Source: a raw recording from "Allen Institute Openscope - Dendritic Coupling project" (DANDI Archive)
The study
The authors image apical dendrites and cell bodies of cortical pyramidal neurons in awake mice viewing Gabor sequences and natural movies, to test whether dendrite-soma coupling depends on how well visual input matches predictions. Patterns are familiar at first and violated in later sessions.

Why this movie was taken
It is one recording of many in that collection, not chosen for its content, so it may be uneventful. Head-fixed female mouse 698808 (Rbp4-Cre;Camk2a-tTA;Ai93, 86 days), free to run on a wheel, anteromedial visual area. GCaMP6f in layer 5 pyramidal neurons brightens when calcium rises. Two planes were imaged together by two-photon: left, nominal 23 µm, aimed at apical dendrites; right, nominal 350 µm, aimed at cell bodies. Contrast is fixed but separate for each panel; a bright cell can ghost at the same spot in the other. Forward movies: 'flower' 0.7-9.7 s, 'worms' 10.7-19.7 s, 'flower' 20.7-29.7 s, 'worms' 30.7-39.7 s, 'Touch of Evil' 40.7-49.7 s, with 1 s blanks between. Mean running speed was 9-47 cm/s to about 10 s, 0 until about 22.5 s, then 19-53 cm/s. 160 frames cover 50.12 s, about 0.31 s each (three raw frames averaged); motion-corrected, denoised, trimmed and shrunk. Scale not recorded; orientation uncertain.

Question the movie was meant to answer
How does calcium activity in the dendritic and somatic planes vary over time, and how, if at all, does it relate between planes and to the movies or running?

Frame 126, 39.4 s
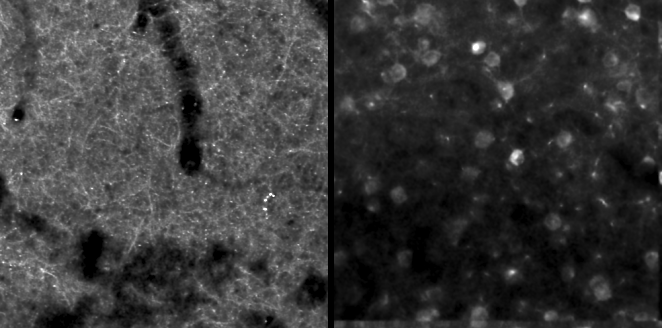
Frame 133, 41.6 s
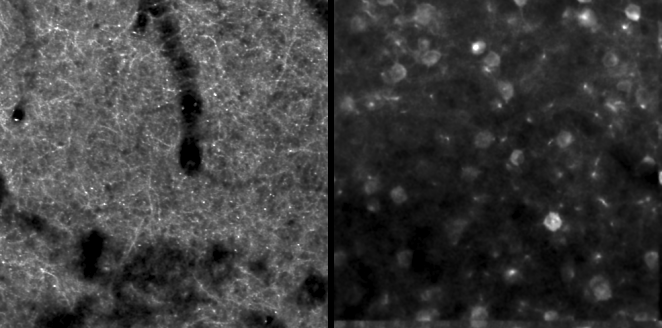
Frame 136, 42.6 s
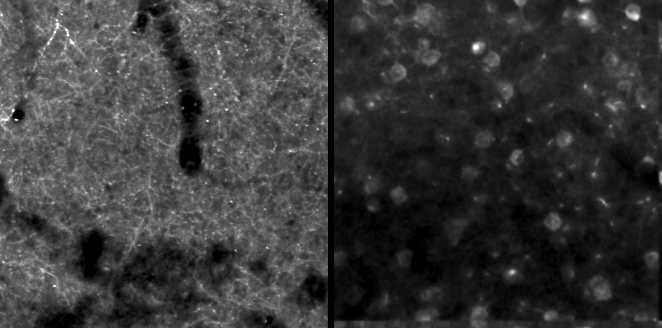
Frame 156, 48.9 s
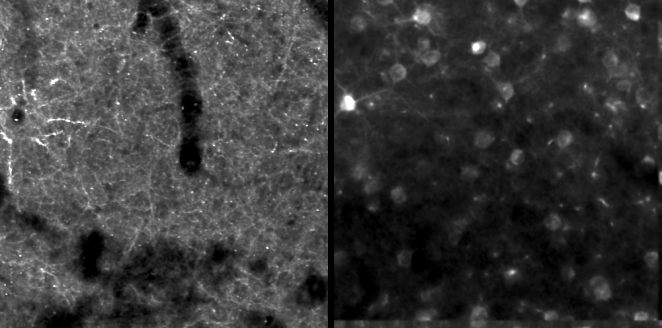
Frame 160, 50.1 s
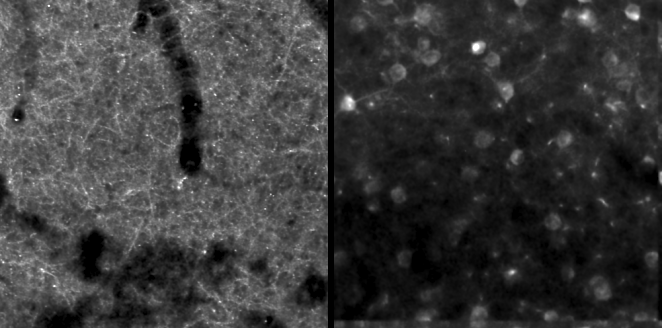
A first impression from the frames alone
Soma leads and outlasts its overlying tuft, and an earlier bright flare leaves the tuft dark. At 48.2 s the soma is intense with dark branches above. At 48.5 s the branches are faint, and at 48.9 s they are bright on several sides of the vessel. They are gone by 49.8 s while the soma stays bright. At 46.3 s the soma flared nearly as brightly without them. Spike duration may therefore gate tuft invasion through summation or fading inhibition. Another soma is also bright at 48.5-48.9 s and could be the parent, and the lag may partly reflect different indicator kinetics or the three-frame averaging.

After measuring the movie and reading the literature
Late-lighting dendrites probably belong to another cell
Dendrites lit up about half a second after a nerve cell body beneath them, but in their only other clear flare, 17 seconds earlier, that cell body was silent, so they more likely belong to a different cell and cannot show how one cell's body drives its dendrites.

First the limit: no z-stack or unaveraged data are available, so which cell owns these branches cannot be shown, and gating by spike duration cannot be tested from two large flares, one of them saturated.

The timing the reader saw is there. In the second flare the soma reaches half of its rise at 48.12 s and the branches at 48.60 s. The branches peak at 48.9 s and mostly fade by 49.8 s while the soma stays bright. In the flare at 46.3 s most of these branches hardly change. Averaging three raw frames and the authors' denoising blur the lag. Drift and crosstalk do not explain it.

What fails is the step from "above" to "belongs to". The same branches lit at 31.8-32.2 s, when this soma was at baseline: 10 of 12 pieces of the mask rose above three noise units, and the spatial pattern matched the later event at r=0.77, against at most 0.27 for 522 displaced patches (visible). So only 1 of 2 tuft events accompanied this soma, and only 1 of its 2 large flares accompanied the tuft.

Another, fainter branch in the same place brightens in 2 of 2 large flares without visible lag. This survives choosing it on one flare and testing on the other; the two onset maps overlap more than 99.2% of 6,624 other frame pairs. It is the better candidate for this soma's own dendrite, in which case the brief flare did reach layer 1. It is still an inference from two events: the branch rises weakly, about two noise units, at 31.8 s too, and shows no clear signal at the soma's small events.

In traced layer 5 cells of V1, 98.6% of dendritic events have a partner in their own soma; the same paper quotes 83.9% from a GCaMP6f study and warns that GCaMP6f misses sparse somatic firing (PMC6974354). I therefore give another cell about 78%, and this soma with a largely independent tuft about 12%.

I found no parent. Soma B and a diffuse patch began close to the tuft's onset, but each fired strongly at other times with little tuft signal. With six deep-plane onsets at that moment, against a mean of 2.4, coincidence is easy. Two other sessions of this mouse showed neither event, but their planes differ.

No paper on this dataset was found. Loss of somatic events on the way to the tuft is already published with traced cells. Nothing new about coupling is left here; the movie is a caution against pairing somata and tufts by overlap.

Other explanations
(1) Tuft belongs to soma A, recruited late by the long flare, and the 31.8 s event is a dendritic event with little detectable somatic firing: about 12%. For: tuft overlies A, rises during its flare, GCaMP6f can miss sparse somatic spikes. Against: strong tuft event with soma A at 3 against noise 28. (2) Tuft belongs to the diffuse patch (x 25, y 168) or soma B (x 85, y 13): about 6%. For: half-rises 48.54 and 48.38 s against 48.60 s for the tuft; near-pixel correlation of the patch with the tuft 0.96 in frames 141-160. Against: B reaches 510 at 97 with the tuft at 14; the patch reaches 648 at 76 with the tuft at about 80 or less; neither jumps clearly at 102. (3) Crosstalk: about 1%; the left panel at soma A's spot reads 15 and 2 when A is 1047 and 1138. (4) Lag made by denoising and averaging: about 3%. Adjacent frames correlate at 0.92 left and 0.88 right, partly static structure, so sub-second lag is approximate; but the faint branch in the same plane is already up at 154, so plane-wide smoothing alone fails.

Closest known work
PMC6974354 (opened by passages) is nearest: soma, trunk and tuft of identified L5 cells in awake mouse V1. Same: somatic flares without tuft signal are ordinary; about 40% of somatic events fade towards the tuft by amplitude and distance; high-frequency bursts or strong tuft drive give coupled events. Branches of one neuron correlate at about 0.92, and 0.13 in its example of a branch from another neuron. Differs: V1 and traced cells; here AM and untraced. Nothing is left as new about duration gating. PMC10192216 (opened by passages): related dataset, notes many independently active dendritic segments. PMC10860604 (not opened, abstract opening only): pattern-violation responses in somata and apical dendrites.

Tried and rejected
Could not be run: z-stack tracing, unaveraged traces, and duration dependence (2 large soma A flares, the long one saturated). Rejected: crosstalk, motion. Soma B, the diffuse patch and the cell at (142,44) as parent each fire strongly with little tuft signal. The best right-panel site jumping at both 102 and 154-155, (139,44), rose only 64 and is that same cell. Two other sessions: no match. Against my reading: over the whole movie soma A still correlates with the tuft at 0.70, driven by one event (0.09 before frame 146); of 12 pieces chosen from the first flare's onset, only 1 rose strongly in the second (138), three others rose 44-53, about 2-3 noise units. One of the 12 tuft pieces (x 26, y 111) behaves like the faint branch (10.9 and 11 noise units at 148 and 154, 2.2 at 102), so the mask mixes two structures.

